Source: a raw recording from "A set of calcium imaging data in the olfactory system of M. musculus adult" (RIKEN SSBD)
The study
The authors use in vivo two-photon calcium imaging at several stages of the adult mouse olfactory system to compare activity during nasal airflow and during odors at several dilutions.

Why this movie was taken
It is one trial of a concentration series (blank, acetophenone and guaiacol mixtures) in a living, tracheotomized mouse. The label 'Guamix2700' is read as a guaiacol-containing mixture at 1:2700; proportions are unknown. GCaMP3 (brighter when calcium rises) is imaged in the olfactory bulb, inferred to be in mitral/tufted cell dendrites in glomeruli. Artificial sniffing, inferred at one cycle per 0.6 s. Both panels show the same 509 x 24 µm strip, 0.66 µm per pixel, enlarged 3x. Top: fluorescence, gray. Bottom: dF/F against the mean of 48-53 s, 4 µm blur: black no change, red +30%, yellow +80%, white +150% or more, blue -25%, cyan -50%. 207 frames, 0.106 s apart, each averaging 3 scans, cover 48.0 to 69.8 s of a 73 s recording. Stimulus times are not recorded; odor onset near 55 s is only inferred from sampled trials of the series. No motion or bleaching correction; detector offset not subtracted.

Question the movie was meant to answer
Does fluorescence in this strip change during the trial at this dilution, and if so where, when and in which direction?

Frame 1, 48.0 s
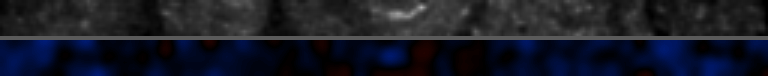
The strip cuts through the glomerular layer of the olfactory bulb, where axons of olfactory sensory neurons sharing one odorant receptor converge on each glomerulus and release glutamate onto mitral and tufted cell dendrites. GCaMP3, inferred to be in those dendrites, shows several patches of fine, speckled neuropil, probably four or five glomeruli, separated by darker gaps that likely hold unlabelled periglomerular cell bodies, glia or vessels. One curved, brighter process in the middle patch may be a thick dendrite or tuft branch; its brightness alone could reflect more indicator or volume rather than higher calcium.

In this system, sensory drive depolarizes the tufts and admits calcium, while periglomerular and short-axon cells restrain them through inhibition. Because the mouse is tracheotomized, artificial sniffing sets nasal airflow, which can itself drive sensory neurons mechanically or carry odor to them. The trial asks whether a guaiacol-containing mixture at 1:2700 excites or suppresses particular glomeruli beyond that airflow background.

For now the dendrites are near rest: most of the strip sits slightly below its own 48–53 s mean, with no glomerulus standing out as active. This shallow, widespread dip could be a trough of the sniff cycle, slow drift or noise; a single frame cannot separate them.

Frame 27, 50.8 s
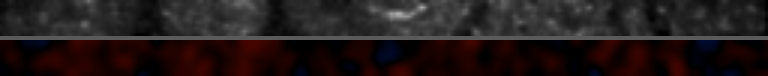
The mitral/tufted dendrites are cycling with the artificial sniff rather than building a sustained response. In four of the five tufts GCaMP3 swings about 4–5% either side of its mean every 0.6 s, with shared peaks near 48.2, 49.0, 49.5, 50.0 and 50.7 s. The first dip was therefore a trough of this cycle, not slow drift or noise.

The match to the inferred sniff makes nasal airflow the likely driver. In other rodent preparations airflow excites sensory axons in about half of glomeruli, by amounts that differ between glomeruli (PMC13116878). The same holds here: the middle tuft barely follows the rhythm, at about 1%, although it lies between tufts that do. The four responsive tufts peak within about 0.05 s of one another, so there is no sign yet of separate sniff phases.

The bright process also shows almost no rhythm. A sharp structure would be the most sensitive to movement, so brain pulsation is an unlikely source. It stays below its mean while brightening slowly, so this is not evidence of inhibition.

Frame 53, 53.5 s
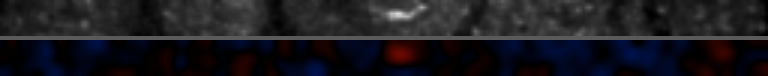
The glomeruli still show no sustained response; the four airflow-sensitive tufts keep their shared 0.6 s rhythm, peaking near 51.2, 51.9, 52.4 and 53.1 s. The middle tuft of mitral/tufted dendrites follows it only weakly, and its brief rise to about +6% at 51.9 s fades over the next few frames as its neighbours fall, so it can momentarily look opposed to them. This is better read as weak coupling to airflow than as a reversal imposed by inhibition.

Slow changes of a few percent ride on the rhythm. By 53.3–53.4 s the adjacent glomerulus and the one beyond the middle have sagged to troughs of about −8 to −9%, while the farthest peaks at about +6–7% at 52.4 and 53.1 s. Such independent wandering suggests glomerulus-specific spontaneous input rather than a strip-wide artefact.

The bright process keeps rising without any sniff rhythm, reaching about +10–14% from 52.4 s and staying there at 53.5 s. Its neighbours do not follow and it holds its position, so this is probably calcium entering one dendrite or cell, although a small focus shift remains possible. It precedes the inferred odor onset, so spontaneous activity is likelier. Because the reference period includes part of this rise, its earlier below-mean values partly reflect a raised baseline.

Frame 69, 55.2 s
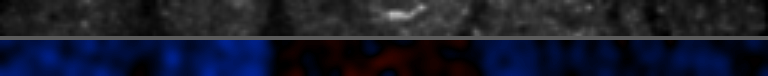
The mitral/tufted dendrites are still cycling with airflow, with no sustained response at the inferred odor onset. The four responsive tufts peak near 53.6, 54.2 and 54.9 s and fall between, while the middle stays within about 3% of its mean. The 54.2 s pulse is the largest in the adjacent glomerulus and the one beyond the middle, at about +10%, so drive varies from sniff to sniff.

At 55.2 s the flanks sit together below their mean, at about −4 to −9%. That trough falls 0.6 s after the one at 54.6 s, exactly on schedule, and the 0.3 s fall leading to it resembles those of earlier cycles. GCaMP3 evidently follows the sniff at this speed, so neither movement nor odor-evoked inhibition is needed to explain it.

The bright process holds about +12–14% until 53.8 s, then subsides to about +5% by 55.2 s. A rise and fall over a few seconds fits a transient calcium load in one dendrite, though a brief focus shift is not excluded.

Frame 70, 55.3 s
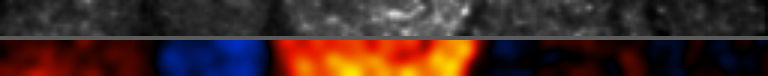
The middle glomerulus has switched on: within one frame, about 0.1 s, calcium rises across the whole tuft of mitral/tufted dendrites, taking GCaMP3 from near its mean to roughly +40 to +80%. This far exceeds the earlier fluctuations and drops steeply at the dark gaps, as expected if one receptor's sensory axons release glutamate onto their shared tufts together. The fine neuropil brightens in place, arguing against a focus shift. The bright process gains proportionally less, probably because its baseline is already high.

The timing fits the inferred odor onset and the upswing of a sniff. This tuft barely followed airflow before, so a guaiacol-mixture response is likelier than a strong air pulse, but it must last or repeat to be convincing.

The near-end glomerulus climbs from about −7% to +10%, more than its usual sniff upswing, so it may be joining. The two beyond the middle turn up only as they do in any sniff. The adjacent glomerulus is the exception: from an ordinary trough of −9% at 55.2 s it slips to −11% instead of turning upward. A missed airflow pulse would be the first sign of suppression, but one frame cannot establish it.

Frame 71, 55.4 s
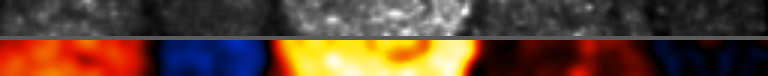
A second glomerulus is clearly recruited while the middle one keeps climbing. Calcium in the middle tuft rises from roughly +40–80% to +80–150% within 0.1 s, so sensory input is probably still driving its mitral/tufted dendrites, although GCaMP3 also lags the calcium it reports. The bright process still gains proportionally less.

The glomerulus at the near end, at about +10% at 55.3 s, reaches about +30–50% throughout its neuropil. It began within about 0.1 s of the middle, so the smaller size of its rise is the clearer difference; its receptor may bind the mixture more weakly.

Between these two, the adjacent glomerulus reaches about −12%, just when its airflow pulse should have peaked. Activity is therefore not simply spreading to neighbours, and scattered light is not raising everything nearby. The missing pulse coincides with its neighbours' activation, so fast lateral inhibition by periglomerular or short-axon cells could be holding it down, but odor blocking its own sensory input would look the same. On the other side, the next glomerulus reaches about +8%, no more than an ordinary sniff peak, and the farthest stays near baseline.

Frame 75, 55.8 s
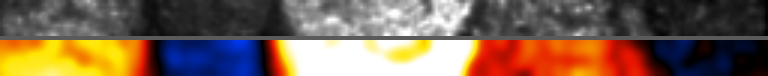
The mitral/tufted dendrites are receiving a second pulse of drive, which recruits a third glomerulus. After the first rise the middle tuft holds near +110–120% and the near-end one sags to about +30% at 55.6 s. Both then climb again together from 55.7 s, the middle past +150% and the near-end to about +80% by 55.8 s, so neither clearly leads.

Such steps suggest sniff-paced sensory input, with calcium from one pulse adding to what remains. The two upswings are only about 0.4 s apart, against 0.6 s for the established rhythm. Odor arriving part-way through an inhalation could explain the short first step, but this is a guess.

The glomerulus beyond the middle stays within its airflow range until 55.7 s, then jumps to about +40% within a frame, perhaps because its receptor needs more accumulated odor. The adjacent glomerulus has deepened from about −12% to −14 or −15% as its neighbours surge and shows no rhythmic rebound. That is the course expected of lateral inhibition, though loss of its own sensory drive fits too. The farthest stays slightly low.

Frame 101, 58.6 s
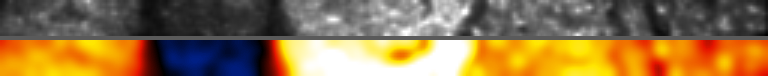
The odor response is sustained but strongly sniff-paced, and a fourth glomerulus has joined. Every 0.6 s the mitral/tufted dendrites refill and partly empty: the middle tuft swings between about +140–150% and +190–200%, the near-end between +55% and +95–100%, and the one beyond the middle between +55–60% and +90%. Five repeated pulses rule out a lone airflow pulse. The swings are several times larger than before 55 s, so each sniff probably now delivers odor, with calcium never fully cleared between sniffs.

The farthest glomerulus builds stepwise, each sniff adding more: peaks of about +16% at 56.1 s, +33% at 56.8 s, +44% at 57.3 s and about +50% by 57.9–58.6 s. Its peaks now trail the others by about 0.2 s, whereas all were nearly synchronous before odor. Lower receptor affinity or slow odor build-up could explain both the gradual onset and the lag.

The adjacent glomerulus stays about 12–15% below its mean, and its sniff rhythm shrinks to about a third of its former size. Suppression of ongoing airflow-driven activity explains both better than movement does, perhaps through lateral inhibition or reduced sensory drive.

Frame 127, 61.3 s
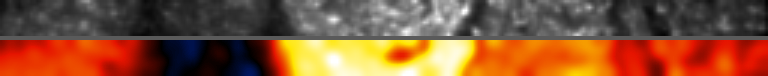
The sniff-paced odor response holds until about 60.8 s, then loses a beat. Pulses at 59.0, 59.5, 60.2 and 60.8 s refill the mitral/tufted dendrites of the middle, near-end and beyond-the-middle tufts together. Peaks slip only slowly, from about +182% to +168% in the middle and from +86% to +79% at the near end, as receptor adaptation, inhibition or bleaching could produce. The pulse due near 61.3 s is only a faint shoulder: the middle falls to about +120% and the near-end to +36%. A missed pulse after five seconds of regular ones suggests that odor delivery is ending.

The farthest glomerulus keeps the same rhythm about 0.2 s later, swinging between roughly +25% and +45–50%. Its apparent independence is this lag; its average level holds near +35–40%, and it has no missed pulse yet.

The adjacent glomerulus eases slightly, to about −10%, with its rhythm still nearly absent, then rises abruptly to about −2% at 61.3 s. It leaves suppression as its neighbours lose their pulse, as expected if they, or the odor itself, were holding it down. One frame cannot establish recovery.

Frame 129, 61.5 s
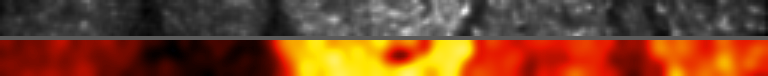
Three of the odor-driven glomeruli are losing calcium together, while the suppressed one has returned to rest. Between 61.3 and 61.5 s, GCaMP3 falls steadily in the middle tuft to about +80–90%, in the one beyond it from roughly +50% to +30%, and in the near-end tuft from about +36% to +17%. Mitral/tufted dendrites are probably clearing calcium faster than the weakening sensory input admits it. All three are now below any trough reached since the early recruitment, and follow a nearly absent pulse, so this looks like odor offset rather than a sniff trough. The speed is not unusual: the same tufts shed calcium comparably fast between earlier pulses, so movement or blood-volume changes are not needed.

The adjacent glomerulus rises from just below its mean to about +4%, strengthening the case for recovery. Its rise as its neighbours fall fits weakening lateral inhibition, though returning direct input would look the same. The farthest glomerulus climbs to about +45%, which is its usual delayed sniff peak. It therefore still receives a full pulse when the others do not.

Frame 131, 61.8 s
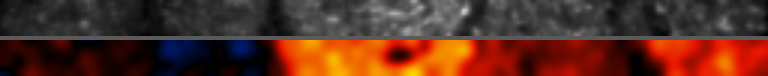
The three strongly driven tufts go on emptying with no new pulse. Between 61.5 and 61.8 s, the middle falls from about +85% to +54%, the one beyond it from +31% to +15%, and the near-end from about +17% to +4%. The fall is smooth and far deeper than the troughs between earlier sniffs, so the mitral/tufted dendrites have probably lost most of their odor drive; strong adaptation would look similar.

The farthest glomerulus slips from about +46% to +32%, no lower than its ordinary sniff troughs. Its input continues while that of the others stops, so the end of drive is glomerulus-specific, perhaps because its receptor still detects lingering odor or its sensory neurons stay active longer.

The adjacent glomerulus dips from about +4% to −3%, still well above its suppressed level of about −10%. A sniff-sized dip around rest suggests that airflow-driven cycling is returning to it as suppression lifts. Lateral inhibition from the weakening neighbours may be fading, but restored sensory input remains an equal alternative.

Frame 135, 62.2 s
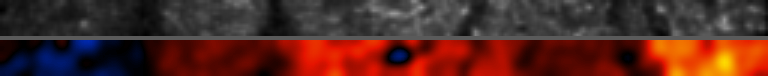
The glomeruli are splitting: two tufts keep losing calcium while two receive another sniff-timed pulse. GCaMP3 in the middle tuft falls from about +54% to +27%, slowing smoothly, as expected when mitral/tufted dendrites clear calcium without new drive. The near-end tuft slips from near baseline to about 5% below its mean, without any pulse. Receptor adaptation or lingering inhibition could explain this, although it is still no larger than pre-odor sniff troughs. The tuft beyond the middle levels off near +12–16%.

The adjacent glomerulus climbs from about −3% to +15% at 62.1 s, higher than its pre-odor sniff peaks. Airflow-driven input is back there, and release from inhibition or rebound may be exaggerating it. The farthest dips to about +28% at 61.9 s, then rises to +48% at 62.2 s, as high as during the main response, so its mitral/tufted dendrites still receive strong rhythmic input. A strip-wide artefact could not lower two tufts while pulsing two others.

The bright process falls below its mean, but its reference includes its own earlier rise, so this need not be inhibition.

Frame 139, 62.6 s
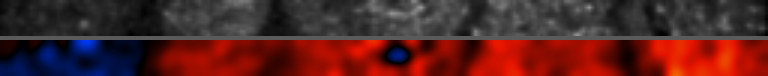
Two glomeruli receive a fresh sniff pulse while the middle tuft keeps draining. The adjacent glomerulus, suppressed for most of the response, and the one beyond the middle, which was excited, sag to about +4% and +8% by 62.3–62.4 s, then climb together to about +18% and +22% at 62.6 s. The adjacent one's troughs at 61.8 and 62.4 s are 0.6 s apart, matching its pre-odor rhythm. Airflow-paced sensory input is therefore the likeliest driver. Rebound from inhibition could add to the adjacent tuft's unusually high peak, but the rise beyond the middle, after its odor-driven calcium had fallen to about +10%, suggests renewed excitation in a previously excited tuft.

The middle tuft eases from about +27% to +19%. The farthest falls from +48% to +24% at 62.5 s and is already rising again at 62.6 s, a normal delayed sniff trough rather than drainage. The near-end tuft stays about 6% below its mean without its usual rhythm. The lost rhythm makes reduced excitability or reduced input more convincing than drift; adaptation or lingering inhibition could each cause it.

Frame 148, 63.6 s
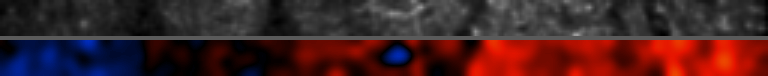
The glomeruli have separated into those that follow the sniff and those that do not. In the formerly suppressed adjacent tuft, GCaMP3 in the mitral/tufted dendrites falls from about +18% to +2% at 63.0 s, rebounds to +19% at 63.2 s, then empties again by 63.6 s. These swings exceed its pre-odor ones and ride on a raised mean of about +10%, so it has passed beyond recovery into a modest rebound, whether by release from inhibition or restored input.

The glomerulus beyond the middle also rebounds: after its odor-driven calcium drained, its mean rises to about +27%, with peaks of +27% and +32%. Clearance alone cannot raise calcium, so it receives new excitation, perhaps from lingering odor or release from inhibition.

The farthest peaks near +45% at 62.8 s and +38% at 63.4 s, about 0.15 s after the adjacent tuft. This lag was absent before odor, so it suggests odor-linked input still arriving late in each sniff rather than a fixed airflow phase.

The middle tuft drains slowly to about +10% and the near-end stays 6–8% below its mean, both with little rhythm, probably still adapted or inhibited.

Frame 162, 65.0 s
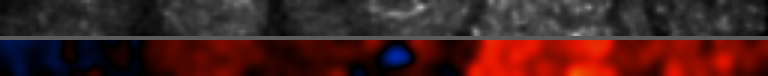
The glomeruli keep cycling on rhythmic, probably sniff-driven input while the remaining odor-linked calcium clears unevenly. In the mitral/tufted dendrites of the formerly suppressed adjacent tuft, GCaMP3 rises to about +16% at 63.9 s, returns to baseline by 64.1–64.3 s, rises again to +15% at 64.5 s and is refilled to about +11% at 65.0 s. Peaks about 0.6 s apart again suit the inferred sniff.

The glomerulus beyond the middle pulses in step, reaching about +39% at 64.5 s and +19% at the next trough, around a steady mean near +25%. Its rebound is therefore lasting, so its sensory neurons may still be delivering odor-driven input. The farthest peaks at 64.0 s and 64.6 s, still about 0.1 s after the adjacent tuft. Its raised baseline is fading, with a trough of about +14% at 64.9 s.

The middle tuft eases from about +10% to +6% with little rhythm. The near-end tuft's undershoot, deepest at about −9% near 63.7 s, lightens to −4% at 64.5 s, deepens, then reaches −2% at 65.0 s. Those two rises coincide with sniff peaks elsewhere, so weak rhythmic drive is probably returning as adaptation or inhibition eases.

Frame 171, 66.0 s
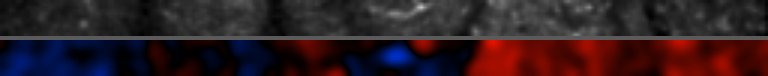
The glomeruli continue their airflow-like cycles, now with little odor-linked calcium outside the tuft beyond the middle. In the formerly suppressed adjacent tuft, GCaMP3 in the mitral/tufted dendrites is about +10% at 65.0–65.1 s, back at baseline by 65.4 s, near +15% at 65.6–65.7 s and at baseline again by 66.0 s, so the roughly 0.6 s rhythm persists. The farthest follows about 0.1–0.2 s later, with its trough at 65.6 s and peak at 65.8 s. The same lag was absent before odor, so it points to slower or later odor-linked drive in this tuft rather than to brain pulsation or a fixed airflow phase.

The farthest tuft's trough reaches about +9%, its lowest since the response built up, so odor drive there is probably fading. The one beyond the middle still swings between roughly +15% and +30%. Its persistent rhythm suggests repeated input rather than slow calcium clearance alone.

The middle tuft drains almost to baseline. The near-end tuft slips back to about −5%, still with only weak rhythm, so its approach to baseline at 65.0 s was not full recovery; adaptation, inhibition or slow drift remain possible.

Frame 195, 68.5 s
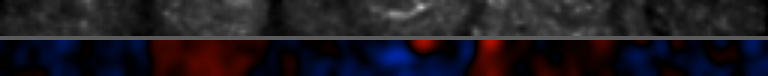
The glomerulus beyond the middle, the last to keep a sizeable calcium elevation, is winding down in sniff-sized steps. Its mitral/tufted dendrites peak at about +22% at 66.3 s, +26% at 66.9 s, +23% at 67.5 s and +16% at 68.1 s, then reach a trough near +3% at 68.5 s; only its edge stays raised. Fading peaks on an unbroken rhythm suggest a gradual loss of lingering drive, and the low value at 68.5 s is at least partly an ordinary trough.

The farthest tuft follows the same course, its peaks declining from about +18% to +10% and its last trough just below its mean. The adjacent tuft keeps a full rhythm between about −6% and +12%, peaking every 0.6 s slightly ahead of the farthest, and is rising at 68.5 s while the others bottom out.

The near-end tuft now cycles with the sniff again, touching +2–3% at peaks near 66.9, 67.6 and 68.0 s, so its undershoot has mostly lifted and airflow drive has returned. The middle tuft dips slightly below baseline. The bright process's lasting, side-by-side loss and gain suggests slight tissue displacement, weakening a calcium explanation for its present dip.

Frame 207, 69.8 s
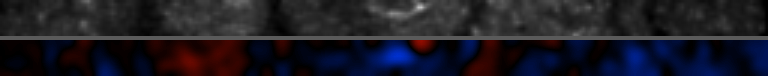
The glomeruli are back on weak, airflow-like cycling, with almost no odor-linked calcium left. In the mitral/tufted dendrites beyond the middle, GCaMP3 reaches about +11% at 68.7 s, empties by 69.1 s, rises again to +10% at 69.4 s and ends at baseline, with the farthest following at slightly smaller amplitude. These swings resemble those before odor, so the remaining signal there is probably airflow alone.

The formerly suppressed adjacent tuft reaches baseline at 69.0 and 69.5 s and about +6–7% at 69.2 and 69.8 s, about 0.1–0.2 s ahead of its partners. These roughly 0.6 s cycles again fit the inferred sniff. The near-end tuft reaches about +4% at 69.3–69.4 s and swings almost as widely as before odor, so its undershoot has largely ended. The middle stays slightly low and nearly without rhythm, as it was at the start; its process still suggests displacement.

Over the trial, four glomeruli were excited and one lowered about 15%. The timing favors an odor response, but without recorded stimulus times this remains inferred.

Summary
In each glomerulus, sensory axons sharing one odorant receptor excite mitral/tufted dendrites, inferred to carry the GCaMP3, while local interneurons restrain them. From 48 to 55 s, four of the five tufts cycled together by 4–5% every 0.6 s, probably driven by sniffed air; the middle one barely did. At 55.3 s the middle tuft switched on within about 0.1 s, reaching about +200% by 55.9 s. The near-end tuft began within 0.1 s of it, the one beyond the middle at 55.8 s, and the farthest built up sniff by sniff from about 56.1 s. All four then pulsed every 0.6 s, with swings several times larger than before (about 20% either side of the mean, about 10% in the farthest). The adjacent tuft missed its airflow pulse at 55.4 s, fell to about −15% and lost most of its rhythm until about 61.3 s. After a last full pulse at 60.8 s, calcium drained from the middle and near-end tufts. The near-end tuft then undershot by 6–9% without rhythm for about 2 s. The adjacent tuft overshot by about 10%, the one beyond the middle rebounded to about +27%, and the farthest faded slowly. By 69.8 s all were near rest, with weak cycling.

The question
Yes, fluorescence changes, and direction depends on the glomerulus. At sniff peaks the middle reaches about +200%, the near-end and the one beyond the middle about +95–100%, the farthest about +50%; one falls about 15%. The 55.3 s frame shows the middle rising beside the lowered tuft; 55.8–61.3 s shows the sustained, sniff-paced response; 61.5 s shows its decline; 63.6 s shows rebound, uneven clearance and the near-end undershoot; 69.8 s shows near-complete return. In the blank trial of the same strip the 0.6 s rhythm is present, but tuft averages rise only a few percent from about 55 to 61 s, and the adjacent tuft rises by about 8–9% rather than falling. The changes here are therefore odor-linked. They are not specific to guaiacol: the guaiacol 1:900 and acetophenone-mixture 1:8100 and 1:300 trials excite the same four tufts and lower the same one, only briefly at acetophenone 1:300. Stimulus times remain unrecorded, each condition is one trial, and the unsubtracted offset makes percentages unreliable between glomeruli. The bright process's late local changes are partly displacement.

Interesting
1. The suppressed glomerulus starts from an ordinary sniff trough, fails to rebound as the middle switches on, deepens as its neighbours surge, and loses its airflow rhythm. The missed rebound recurs in the other odor trials. Lateral inhibition or reduced sensory input could each do this. In other work, suppression of mitral/tufted tufts survived a GABA-B receptor blocker but was abolished by blocking glutamate receptors, which favours circuit inhibition (PMC8578712). Confidence in the lowering is high, in its cause low. Test: image sensory axon terminals, and block GABA receptors locally.

2. Offsets differ more than onsets: the middle and near-end tufts drain at once, the near-end undershoots without rhythm, and the one beyond the middle drains and then rises again. The near-end undershoot and this rebound recur in the other odor trials but not in the blank. Adaptation, lingering odor or release from inhibition are possible. Moderate confidence. Test: give each component alone at several dilutions with recorded valve times.

3. The farthest tuft cycles in step with the others before odor, but lags by about 0.2 s during it and 0.1–0.2 s afterwards. The lag recurs in the other odor trials and not in the blank, so odor, not a fixed airflow phase, probably delays its input within each sniff. Fairly high confidence in the lag, low in the cause; there are only about six frames per cycle. Test: record airflow, change the sniff rate, image faster, and image the sensory axons of the same glomerulus.

